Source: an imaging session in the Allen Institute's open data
# Sst cells in visual cortex: images switch them on, arousal sets the volume

The mouse in this session hardly ran. It sat, fidgeted, took a few slow steps, and after 45 minutes gave up on its task. Yet those small changes of state governed its somatostatin-expressing (Sst) inhibitory neurons about as strongly as the choice of picture on the screen. A shuffle of 2 cm/s went with a tripled visual response in seven cells. Giving up the task, by itself, changed little. And four cells that were almost silent for an hour proved to respond sharply to particular moments of a film.

## The circuit and the experiment

Other work has established the wiring. Most Sst cells in upper cortex inhibit the dendrites of pyramidal neurons. They pool excitation from nearby pyramidal cells through facilitating synapses, which transmit the first spike weakly and later spikes strongly. They therefore supply delayed feedback inhibition when local activity is sustained. They also inhibit, and are inhibited by, a second class of interneuron, the VIP cells. Experience shifts this balance: familiar gratings recruit Sst cells more than novel ones do (Hayden et al., 2021), and familiar images suppress VIP cells in the task used here (Garrett et al., 2020).

This session followed 13 of the Sst cells visible in one plane, 275 µm deep in primary visual cortex, roughly lower layer 2/3. The animal was a 172-day-old male that had seen the same eight natural images in 36 earlier sessions. An image flashed for 250 ms every 750 ms, and the mouse earned water by licking when it changed. Occasionally a flash was omitted. Five minutes of grey screen came before and after the hour-long task, followed by ten showings of a 30-second film.

The mouse was an impulsive worker. It caught 76 of 121 changes, but also licked at a third of the unchanged flashes on which a change could have come. After its last reward, at 44.5 minutes, it ignored all 91 remaining changes.

Activity was read from the calcium indicator GCaMP6f, with the glow of surrounding fibres (the neuropil) and stray screen light subtracted. A response is the rise in fluorescence after a flash. A transient is a peak at least six times the noise, probably a burst of spikes. Silence thus means no detectable bursts, and fold changes in fluorescence may exaggerate those in firing. All measurements below come from this one mouse.

## 1. Eight cells fire for images and almost never without them

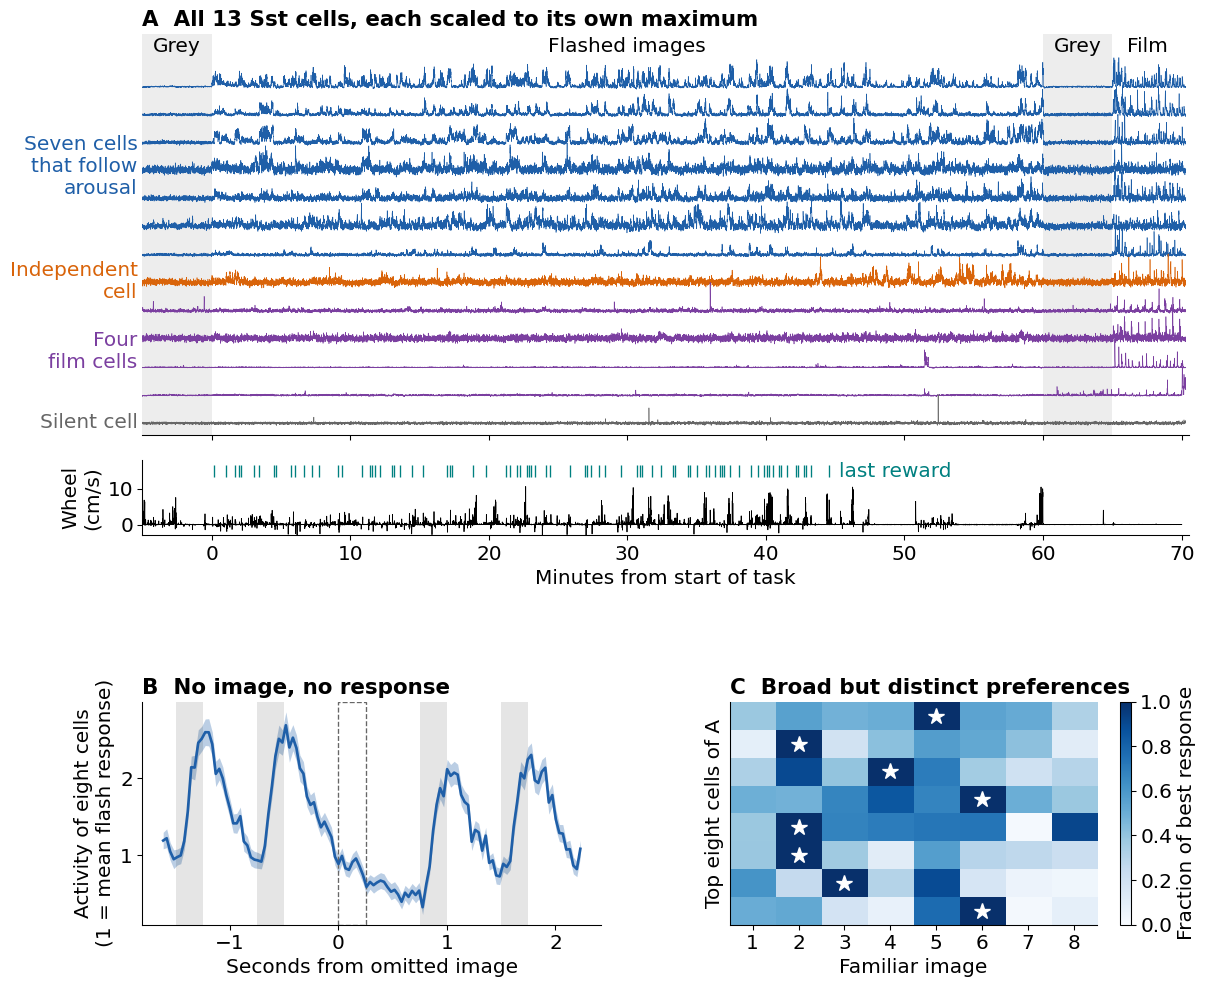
Eight of the 13 cells responded clearly to the flashes. Together they produced 5,521 transients during the hour of images and two during ten minutes of grey screen (panel A). Their signals reached half height 100–170 ms after image onset and peaked at 230–340 ms. When an image was omitted, the signal simply decayed (panel B). The cells neither replaced the missing response nor marked its absence, and as a group they answered the next image about normally.

Their tuning was broad but individual (panel C). The eight cells had five different favourite images. Six kept their pattern of preferences from the first half of the task to the second (correlations 0.6–0.9), while two, including the strongest, drifted (0.3–0.4). The 13 cells' responses identified the image on 33% of held-out flashes, against 12.5% by chance, or 53% counting signal left over from earlier repeats.

The strongest cell produced 44% of all transients in the task, with a median size of 34% above baseline and a maximum of 151%. It responded detectably to 63% of flashes, the other seven to 6–29%. Much of that gap reflects visibility: it was a bright cell, and relative to resting brightness three dim ones responded 60–80% as strongly. An average flash detectably recruited 1.8 of the 13 cells. Cells tended to join in together: four or more responded on 14% of flashes, where independent cells with the same preferences would have managed 8%.

The likely explanation is that each cell samples a different, overlapping set of pyramidal neurons, and bursts only when that set is strongly active. A grey screen rarely takes it that far.

## 2. A little arousal triples the response

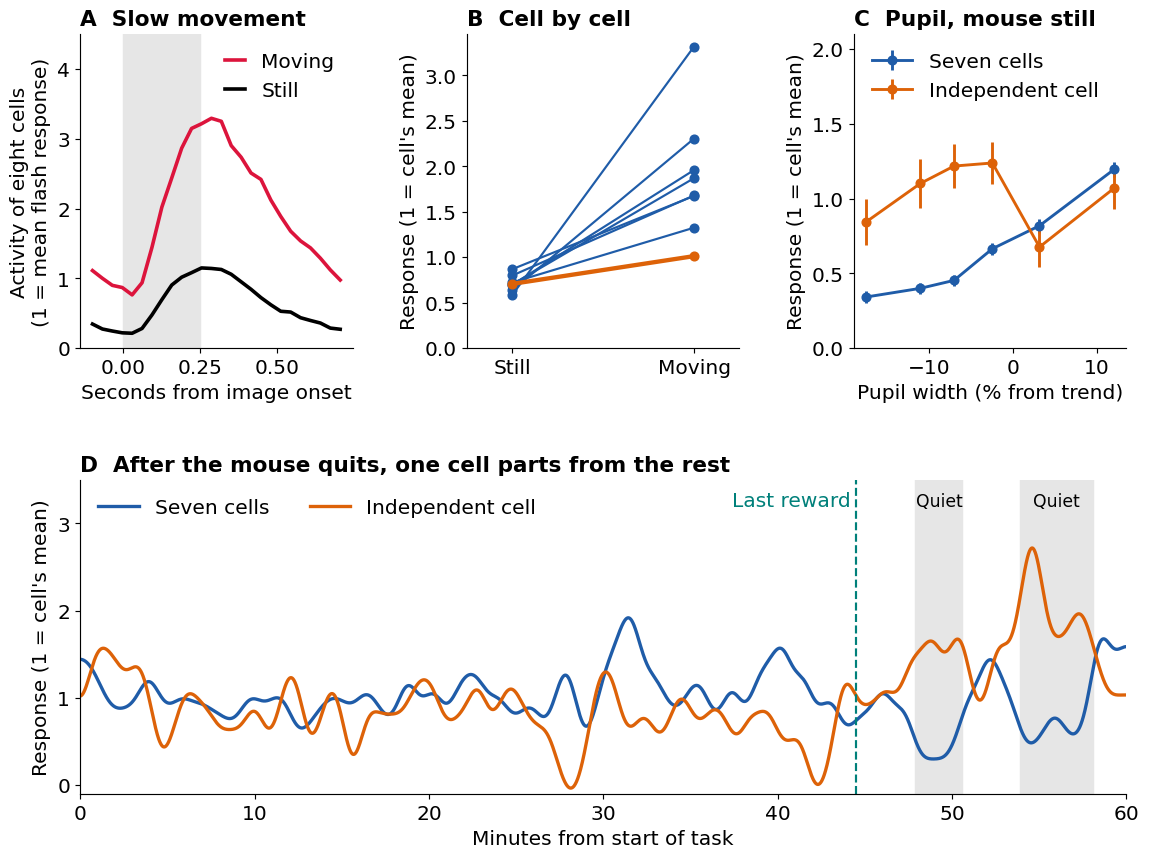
The wheel turned faster than 1 cm/s for only 6% of the task, at a median of 1.8 cm/s. In those moments seven of the eight cells responded 1.8 to 5.7 times more strongly than to the same images during stillness, about threefold as a group (panels A and B). Each of the seven effects exceeded what time-shifted behaviour produced (p < 0.001).

Movement was not required. With the mouse still, the seven cells responded 2.8 times more strongly in the third of flashes with the widest pupil than in the third with the narrowest (panel C). The pupil was only about a quarter wider. This comparison discounts a slow widening of the pupil over the hour; with that left in, the ratio is 1.7. The cells' fluctuations ran slightly ahead of the pupil, by about one flash, as expected if a common signal reached cortex before the sluggish iris could follow.

In the strongest cell, behavioural state predicted 25% of the flash-to-flash variance in held-out data, and image identity only 4%. State outweighed the image in four of the eight cells. The strongest cell's tuning kept its shape during movement and was scaled up about threefold. Arousal also made the population more informative: in the still mouse, responses identified the image on 33% of flashes with a wide pupil and 21% with a narrow one.

Arousal seemed to need a stimulus to act on. During the task, movement raised the strongest cell's average signal by 18% of baseline. On the grey screen it moved none of the eight cells by as much as 1%, although the mouse supplied only 17 seconds of such movement. One cell was a partial exception, staying mildly active through omitted flashes when the mouse moved.

Brain motion does not explain the gain, which was 3.3-fold on the steadiest flashes. Licking and eye position predicted little further once pupil and movement were known. The neuropil, made of Sst fibres, nearly doubled its own response during movement, so the effect probably extends well beyond these seven cells.

A simple account of locomotion has VIP cells silencing Sst cells. These results instead agree with reports that running boosts Sst cells during visual stimulation (Pakan et al., 2016; Dipoppa et al., 2018), and show the boost in an animal that is barely moving. Those studies found no such boost in darkness, but Dipoppa and colleagues did find one on a grey screen, which this mouse's few slow steps did not reproduce. Probably arousal strengthens pyramidal responses, and facilitating synapses magnify the increase. Acetylcholine acting directly on Sst cells, or a wider pupil admitting more light, could also contribute.

## 3. The cells follow arousal more than the task

When the mouse quit, the seven arousal-sensitive cells kept 88% of their earlier response (panel D). Movement still amplified them, 3.5-fold compared with 2.9-fold while the mouse worked.

That average hides large swings. In two quiet spells totalling seven minutes, with the wheel at rest and the eyelids slowly narrowing, the seven cells fell to 45% of their working level. In the rest of the idle period they stood at 121%. They recovered whenever the mouse stirred, although it was no longer earning anything, so neither bleaching nor fatigue explains the dips.

The cells also said little about the mouse's decisions. Their response to a change ranked a hit above a miss in 57% of pairs, which was indistinguishable from chance (76 hits, 45 misses, p = 0.2). The flash before the change did no better. So few cells, and a mouse that often guessed, could conceal a modest effect. Still, the simplest reading is that they receive a general arousal signal that does not depend on whether the images are being used to get water.

## 4. One cell barely follows arousal and gains as the others fade

The eighth cell had clear, stable image preferences, but the pupil made no consistent difference to it. Movement raised its response only 1.4-fold (95% interval 1.0–2.1), comparing within the working and idle periods. That was the smallest gain of the eight, though not clearly below the weakest of the others. Its flash-to-flash fluctuations correlated with those of the other seven at only 0.03, compared with an average of 0.19 among them, but its signal was noisy and one of the seven was just as loosely coupled.

What set this independent cell apart came after the mouse quit. Its response grew 1.9-fold, with the same favourite images. In the quiet spells, while its neighbours halved, it reached 2.2 times its working level. The rise survived matching for eye position, and the neuropil around it gained only 8%.

The mouse quit only once, however, and a slow fluctuation could have lined up with that event by chance (p = 0.06). The cell also became 27% brighter at rest relative to its background, so a drift in focus may account for part of the gain.

Molecular subtypes of interneuron are known to differ in how brain state affects them, in step with their acetylcholine receptors (Bugeon et al., 2022). A guess is that this cell belongs to a different subtype from its neighbours. If the pattern is general, falling arousal changes which Sst cells supply inhibition as well as how much they supply.

## 5. A changed image prolongs the response

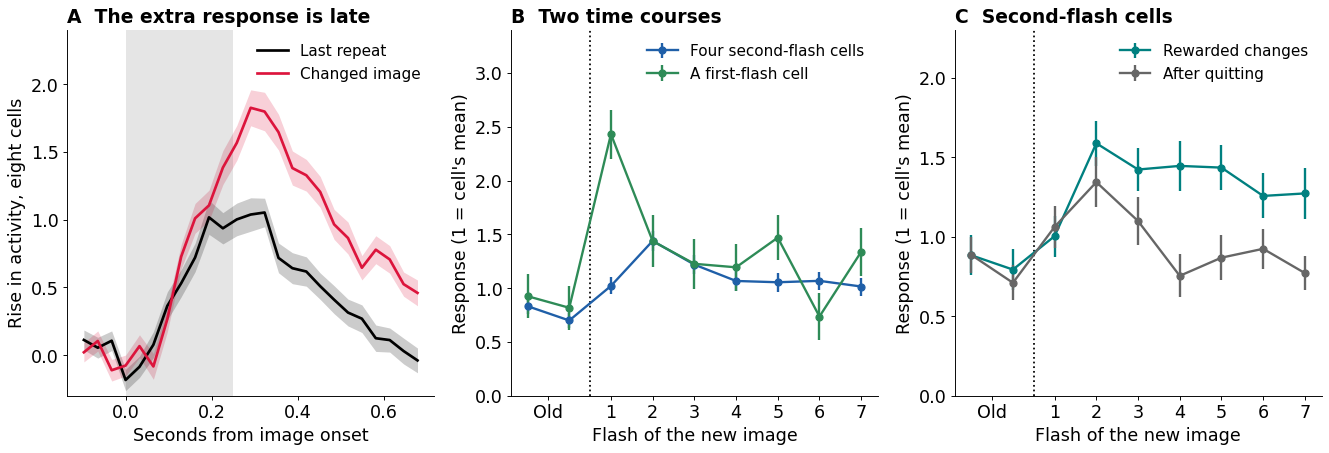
As a group, the eight cells responded 1.6 times more strongly to a changed image than to the last repeat of the old one (95% interval 1.35–1.95, 200 changes), although two showed no increase. Most of the extra activity came late (panel A). The initial rise, up to 180 ms, was not reliably different, with a ratio of 1.1 (0.8–1.7). The further rise, out to 400 ms, was 2.3 times larger after a change (1.7–3.3). A repeated image drove a response that levelled off at about 200 ms, whereas a new one kept it climbing for another tenth of a second.

The median lick on a hit came at 404 ms, but licking and reward were not the cause. The enhancement was still 1.7-fold after the mouse had quit. In the neuropil and the strongest cell the initial rise was already 1.4 times larger, so the noisier cell bodies may overstate the delay.

The probable mechanism is adaptation upstream. Pyramidal cells that have been shown the same image many times would fire briefly, while a new image would recruit rested cells that fire for longer. Facilitating synapses would favour exactly that later part. Repetition never shut the Sst cells down, however. After 30 or more flashes of one image they still gave 74% of their average response.

## 6. Four cells respond most to the second flash

Simple adaptation predicts that the first flash of a new image should be the most effective. One cell clearly behaved that way, tripling its response at the change and losing 41% by the next flash (panel B). Its response was also about 1.6 times larger after an omission, as though any pause let its inputs recover.

Four other cells responded 1.4 times more to the second flash than to the first (1.26–1.61), and the direction held for each of them in both odd and even changes. The clearest of them did not register the change at all at first. Its responses to the old image, the first new flash and the second were 2.8%, 2.9% and 5.4%. For these cells, activity peaked about a second after the change, well after the mouse had decided whether to lick.

Arousal probably explains some of this (panel C). After rewarded changes the pupil widened by 9%, the second flash was 1.6 times the first, and responses stayed high for several seconds. After quitting the pupil widened by only 1%, and a smaller, briefer peak remained, at 1.3 times (1.04–1.56).

Two observations call for caution. The neuropil responded equally to the first and second flashes, so the delayed peak is not a property of the whole Sst network. And the indicator brightens more steeply when calcium is left over from a previous flash, which could mimic a build-up. Other work has found both depressing and sensitizing Sst cells in this area (Heintz et al., 2022). Differences in the balance of adaptation and synaptic facilitation are a plausible source of the two time courses here, but remain a guess.

## 7. The film drives four cells that the task left idle

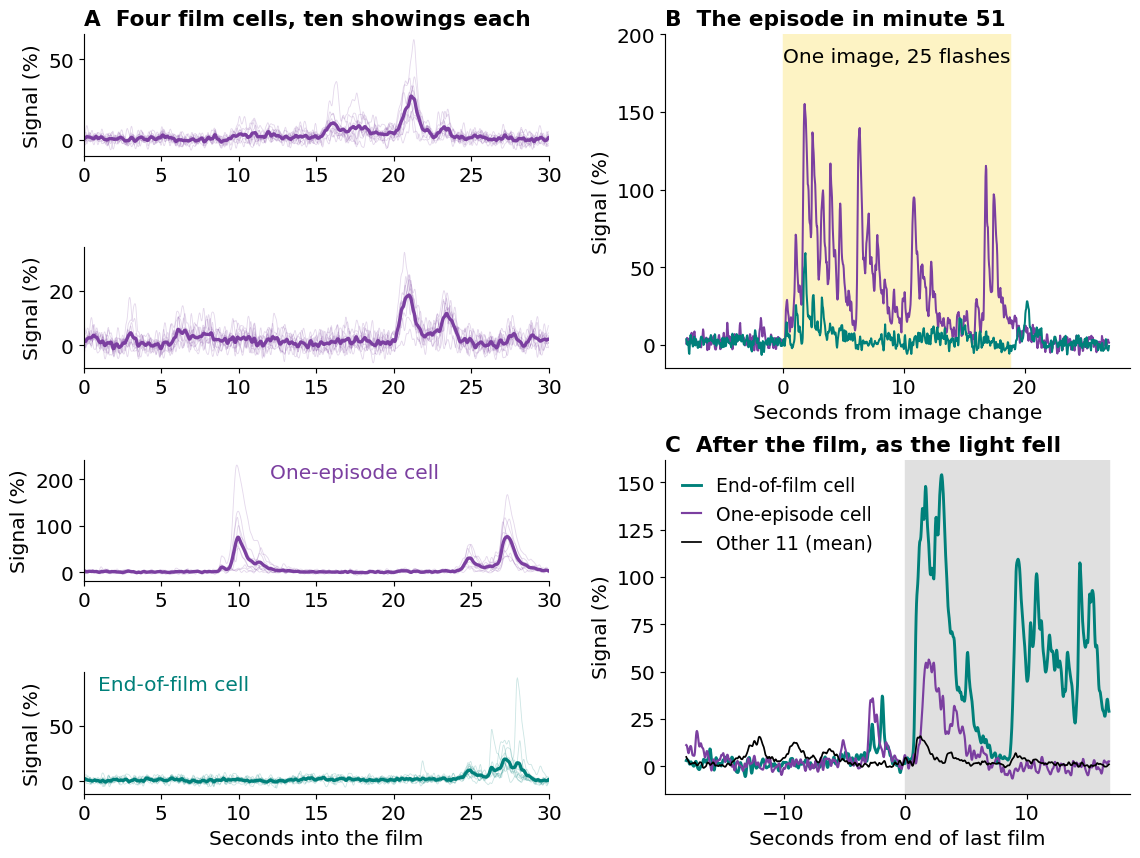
Five cells were nearly silent through the task. One stayed so, with seven transients in the whole hour and none in the film. The other four followed the film (panel A). They went from 0.02–0.8 transients a minute in the task to 3.8–7.2 in the film, while the eight flash-driven cells fell from an average of 11.5 to 8.2. One film cell produced a single transient in the hour of flashes and 21 in five minutes of film. Three of the four woke only with the film; the fourth was already firing as often on the preceding grey screen.

Their film peaks were 6 to 15 times their peaks for their best training image, and each cell stayed above half its peak for only 3–7% of the film. The mouse was motionless, and the peaks returned at the same moments across showings. In all, 12 of the 13 cells followed the film reproducibly, with correlations of 0.69–0.93 between alternate showings. The split between groups is not absolute, since one flash-driven cell also favoured the film about fivefold.

Sst cells are often described as broadly tuned poolers of local activity. Here four of 13 were highly selective, and the task alone would have made them look almost unresponsive. They may need motion, or input sustained beyond a 250 ms flash, or a feature that these eight images lacked. The film also came last and was far less practised than the images, and this session cannot separate those possibilities.

## 8. Two film cells share two rare outbursts

One film cell had a single dramatic episode during the task, in minute 51 (panel B). It began bursting when one particular image appeared, reached over 150% above baseline, and stopped when the image changed 19 seconds later. Its signal averaged 50% after those flashes and under 6% in each of the other 27 runs of the same image. All 14 of its large transients in the task fell within this episode. The bursts followed the flashes, the brain moved little, and the neuropil showed nothing comparable. A second film cell joined in at the start with its own largest transient of the task, about 60%.

Just before and after the episode, the eye was turned further to one side than in 98% of the task. Other images seen from a similar eye position did nothing. Eye tracking failed during most of the episode itself, so the explanation is a guess: a shifted gaze brought just the right piece of the picture into the cells' receptive fields.

The second cell produced about a dozen transients in the hour of flashes, none on the first grey screen and about 20 on the second, when the other 12 cells managed three between them. In the film both cells fired around the point where background light in the recording was lowest. When the film ended and that light dropped further, apparently because the display darkened, the second cell gave its largest response of the day (panel C). It peaked at 153% and averaged 60% over the last 16 seconds, while no other cell averaged above 9%. Its partner briefly reached 56%, and four flash-driven cells also gave short bursts.

That happened once, the display was not logged, and the eye opened wide and the brain shifted, so startle is as plausible a cause as dimming. Because the pair fired together on both occasions and in the film, they may share input, perhaps from cells that prefer dark features.

## What this patch of cortex suggests

In this mouse, most Sst activity required the right visual input, grew with arousal, and lasted longer when the image had just changed. It showed little trace of the decision to lick. If these signals translate into transmitter release, pyramidal dendrites receive the most inhibition when an alert animal has just been shown something different, which is also when their excitation should be greatest. That suits a role in keeping excitation in proportion, although no pyramidal cells were recorded to test it.

The average describes only about half of the cells. Within one field of view, Sst neurons differed in how strongly arousal moved them, in which flash they favoured, and in whether images the mouse had practised on for 36 sessions drove them appreciably.

